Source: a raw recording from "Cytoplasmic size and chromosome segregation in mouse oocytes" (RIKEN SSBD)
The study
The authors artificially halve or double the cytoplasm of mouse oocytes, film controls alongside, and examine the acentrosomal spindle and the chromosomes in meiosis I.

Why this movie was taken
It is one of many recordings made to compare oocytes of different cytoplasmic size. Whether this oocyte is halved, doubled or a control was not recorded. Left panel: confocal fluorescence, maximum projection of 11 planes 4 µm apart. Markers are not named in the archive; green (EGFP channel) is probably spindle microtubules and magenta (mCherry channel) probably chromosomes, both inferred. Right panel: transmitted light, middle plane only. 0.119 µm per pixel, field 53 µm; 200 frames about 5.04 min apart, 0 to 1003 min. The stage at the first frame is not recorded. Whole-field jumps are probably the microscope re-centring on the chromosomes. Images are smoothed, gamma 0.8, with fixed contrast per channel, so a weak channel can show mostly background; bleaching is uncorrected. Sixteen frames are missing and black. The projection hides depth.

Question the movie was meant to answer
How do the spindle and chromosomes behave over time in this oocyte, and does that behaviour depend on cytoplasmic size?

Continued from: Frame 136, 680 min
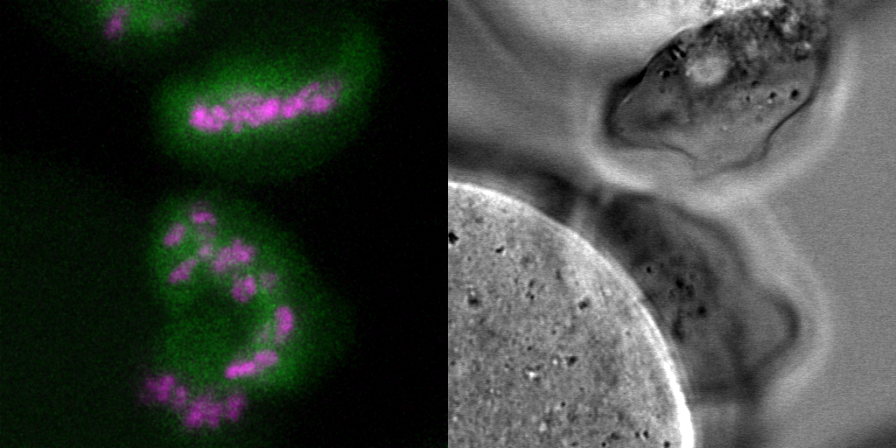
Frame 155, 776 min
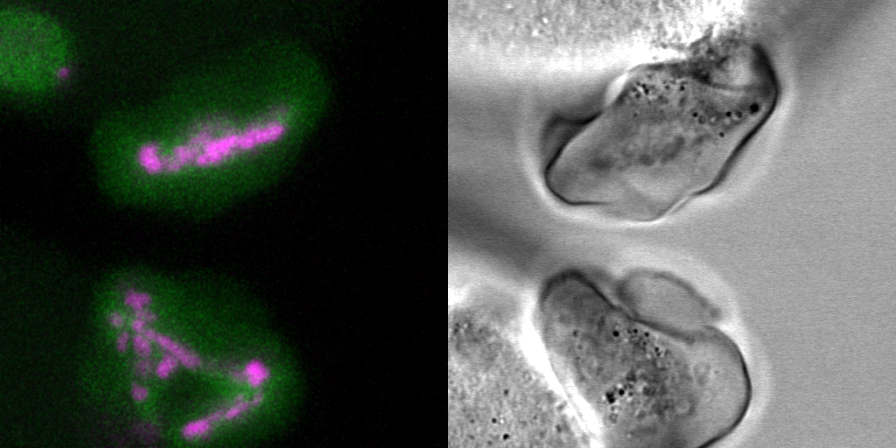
The polar body is holding its chromosomes in a plate-like row, with no second division over about 96 min. The row stays 18-19 µm long and about 4.5 µm wide, and its swing of about 10° could come from the lobe turning. Meiosis II conditions, probably high Cdk1, may keep its chromatin condensed. However, the probable microtubule marker lost its last bias towards the oocyte-facing flank by about 690 min and is now diffuse throughout the lobe without poles, so a working spindle is not shown. Its folds also persist with less dramatic reshaping, so cortical activity may be easing.

The neighbour's polar body behaves differently. Its scattered arc of chromosomes is gradually drawn into strings around a chromosome-free, marker-poor centre, most clearly by 746 min. Disorganised microtubules or an excluding compartment could produce this pattern. A cleft appears in its cortex by 726 min and deepens; by 776 min a clear, granule-poor bulge sits there, suggesting blebbing rather than proven division.

The oocyte shows only a rounded marker patch with a chromosome at its edge at 761-776 min, perhaps part of its meiosis II spindle.

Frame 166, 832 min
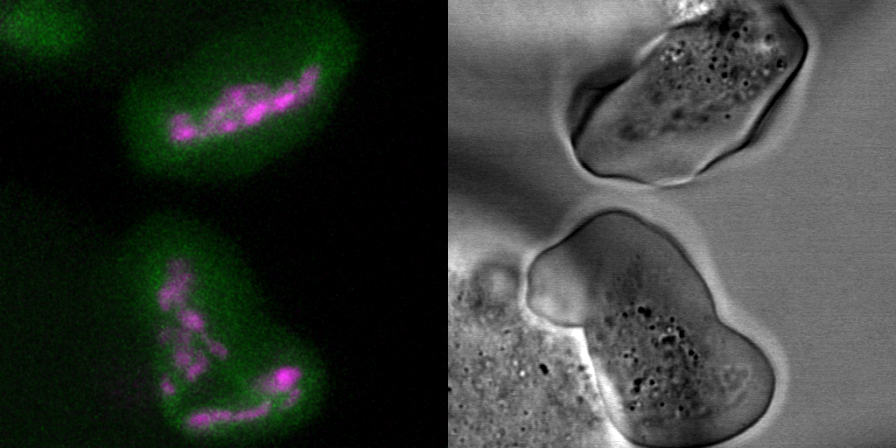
The neighbour's polar body has a restless cortex, and its clear bulge appears to travel around the end of the lobe rather than pinch off. The bulge starts in the cleft at 776 min, rides up over the tip by 786-796 min and smooths into a dome by 811 min, when an out-of-focus shadow flanks the opposite side. By 822-832 min a clear, granule-poor bulge faces the neighbour's oocyte there. In other cells, such circling blebs occur where membrane peels from weak cortical actin while the cortex re-forms behind. A new bleb replacing the old is also possible. Either supports blebbing over division, as no chromosomes enter.

Its chromosome strings also rearrange: the strand toward the brightest body breaks by about 811 min, leaving two groups.

The first polar body barely changes outline, supporting easing cortical activity. Its chromosome row keeps its length of about 19 µm and its width, with small loops showing on the oocyte-facing side, and tilts only about 5° further. Its ends have not separated into two sets, so meiosis II-like division remains absent. The studied oocyte stays mostly out of view.

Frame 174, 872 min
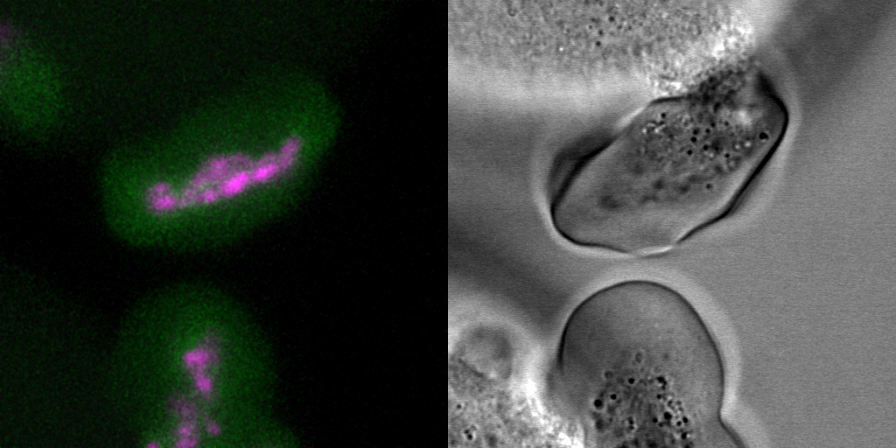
The neighbour's polar body is still blebbing: its clear bulge widens back across the tip instead of pinching off. The bulge broadens from the side facing its oocyte by 837 min, merges with the tip by 847 min and, after a ragged inward kink at 857 min, forms a smooth, granule-poor dome by 867 min. This corrects my picture of one-way circling. Cytosolic pressure has probably pushed weakly anchored membrane outward faster than granules could follow, although movement of the lobe through the single transmitted-light plane may contribute.

The notch opposite sharpens, but the waist stays about 16-17 µm wide and chromosomes still span it, which argues against cytokinesis. Its chromosome strings shift only modestly.

The first polar body holds its outline and its tilted row, still about 18-19 µm long with small loops on the oocyte-facing side, so neither alignment nor segregation is advancing. The studied oocyte still shows a marker patch with chromosome signal at its edge, which fits a persisting meiosis II spindle, but most of it remains out of view.

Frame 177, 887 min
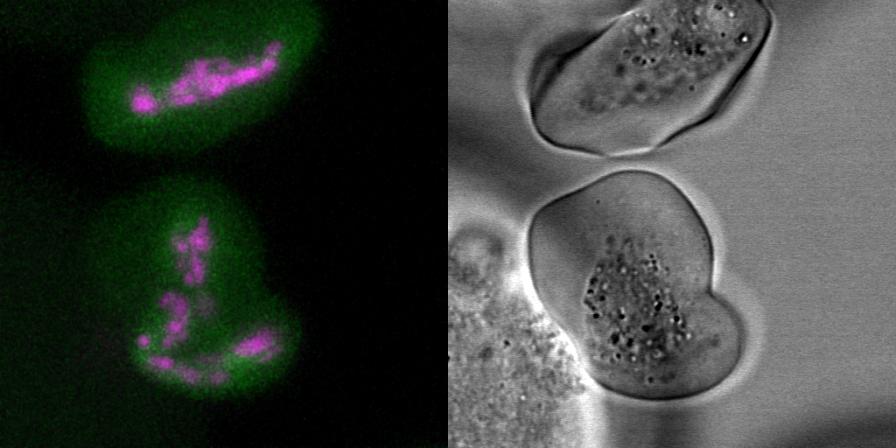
The neighbour's polar body has pushed its clear bulge sideways, toward its own oocyte, while keeping its chromosomes and granules in place. A corner forms on that side of the dome at 877 min and fills into a broad shoulder by 882-887 min, widening the tip from about 19 to 22 µm. The granules and upper chromosome strings stay at the bulge's base, so cytosol probably flows in under pressure while the interior remains held back, perhaps by a cytoskeletal mesh. The notch opposite persists, but chromosomes still lie on both sides of it without forming two compact sets, again favouring blebbing over cytokinesis. The re-centred view shows the lower strings again as an arc along the far margin, ending in the brightest body.

The first polar body's row stays about 19 µm long. One end body stands clear of the others by 882 min, a local loosening rather than segregation of two sets. The studied oocyte has left view, so its meiosis II state is unknown here.

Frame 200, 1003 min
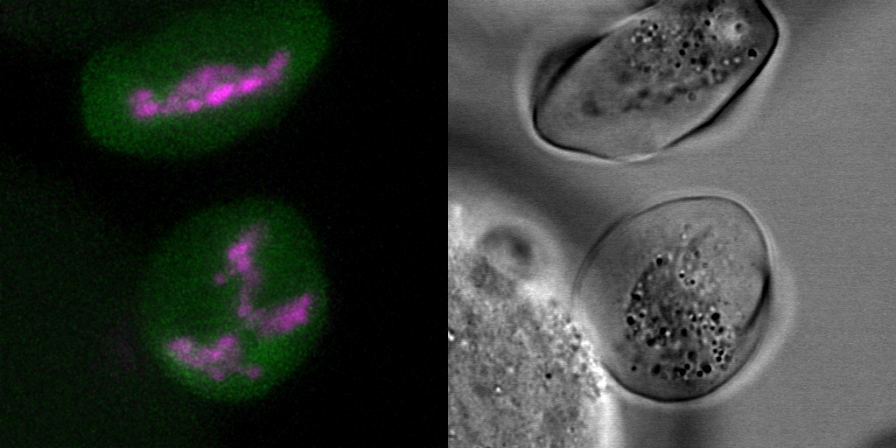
The neighbour's polar body has rounded up and closed its notch instead of dividing, which settles the case against cytokinesis more firmly. The notch shallows only slowly through 963 min; between 968 and 973 min the shoulder and lower lobe merge into a smooth body about 23 µm across, leaving a fold where the notch was. Probably cortical tension evened out and cytosol redistributed, though rolling of the lobe may exaggerate the speed.

Its chromosomes rearrange in the same step. The brightest body leaves the lower arc and projects at the end of the upper strand, while the remaining bodies bunch on the side nearest its oocyte. Without a visible spindle, this looks like passive dragging or turning rather than segregation.

The first polar body holds its row at about 19-20 µm, with diffuse marker and no poles, so it ends unsegregated some 16 h after nuclear breakdown. The studied oocyte returns only in glimpses: a small ring of condensed chromosome bodies with faint marker at 988-993 min fits continued meiosis II without a nucleus, but its outcome remains unseen. Its size class is unknown, so this recording alone cannot test cytoplasmic size.

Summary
The oocyte leaves prophase arrest by dissolving its nucleus at about 40 min, probably through Cdk1 activation. Probable microtubules then appear in several patches from 55 min, as expected of centriole-free assembly, and merge into one mass while the chromosomes spread outward to about 31 µm (151 min). By about 257 min the chromosomes gather into a ring, probably a prometaphase belt, and from about 343 min they form a probable metaphase plate seen nearly end-on. Microtubules flanking tilted bivalents by 484 min support a bipolar spindle. Meanwhile the array moves slowly towards the nearest cortex: its projected gap falls from about 7 µm (131 min) to 3 µm (383 min) and 2 µm (524 min).

Homologues separate between 524 and 534 min, presumably after APC/C releases separase. The central spindle narrows as one set enters the polar body; the neck is very thin by 620 min and its microtubule bridge is gone by 635 min, though abscission is not shown. The oocyte then assembles a meiosis II array without re-forming a nucleus (635-665 min) before mostly leaving view. Its polar body keeps condensed chromosomes in a row to 1003 min, without visible segregation.

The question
This movie answers the question partly: it describes the behaviour but cannot test its dependence on cytoplasmic size. The sequence runs from intact nucleus (0 min) through spread chromosomes on a growing array (131 min) to two separated sets joined by a central spindle (549 min). Anaphase began about 8 h after nuclear breakdown, and no lagging chromosome was visible, although the projection could hide one or an uneven chromosome count. Focused poles were never resolved and end-on views hid alignment. The oocyte's size class is unknown; its edge fits a circle about 73 µm across, within the normal range [PMC4728387]. Edges in three other recordings of the set fit about 54, 62 and 72 µm, and those oocytes reached anaphase about 7.3-8.5 h after breakdown, so four cells show no clear trend with size. Comparison with many halved, doubled and control oocytes of known volume is needed.

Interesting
1. The two polar bodies organise chromosomes differently: a row without poles in the first, scattered strings in the neighbour's (680, 1003 min). A polar body from a smaller oocyte in the set instead builds a two-sided spindle-like array with a plate. Microtubule organisation, polar body volume or time of division may differ. The contrast is clear, the cause uncertain. Brief depolymerisation after the row forms, with pole and kinetochore labels, would test whether microtubules hold it.

2. The anaphase spindle lies along the cortex with a protrusion at each chromosome set, then swings by about 45° as one protrusion becomes the polar body and the granular lobe is lost from view (534-559 min). This resembles spindle rotation in meiosis II, where the losing protrusion collapses [PMC8448345]. I am fairly sure of the swing, less sure of the retraction, because the optical plane shifted. Three-dimensional imaging of actin and myosin, with Ran perturbation, would test this.

3. The oocyte-side half-spindle fades first, and its chromosomes loosen first (559-645 min). Cytoplasmic volume or Cdk1 recovery may differ between the two cells. I am moderately sure of the order, though tilt could distort the fading. A Cdk1 sensor and altered polar body volume would separate these causes.

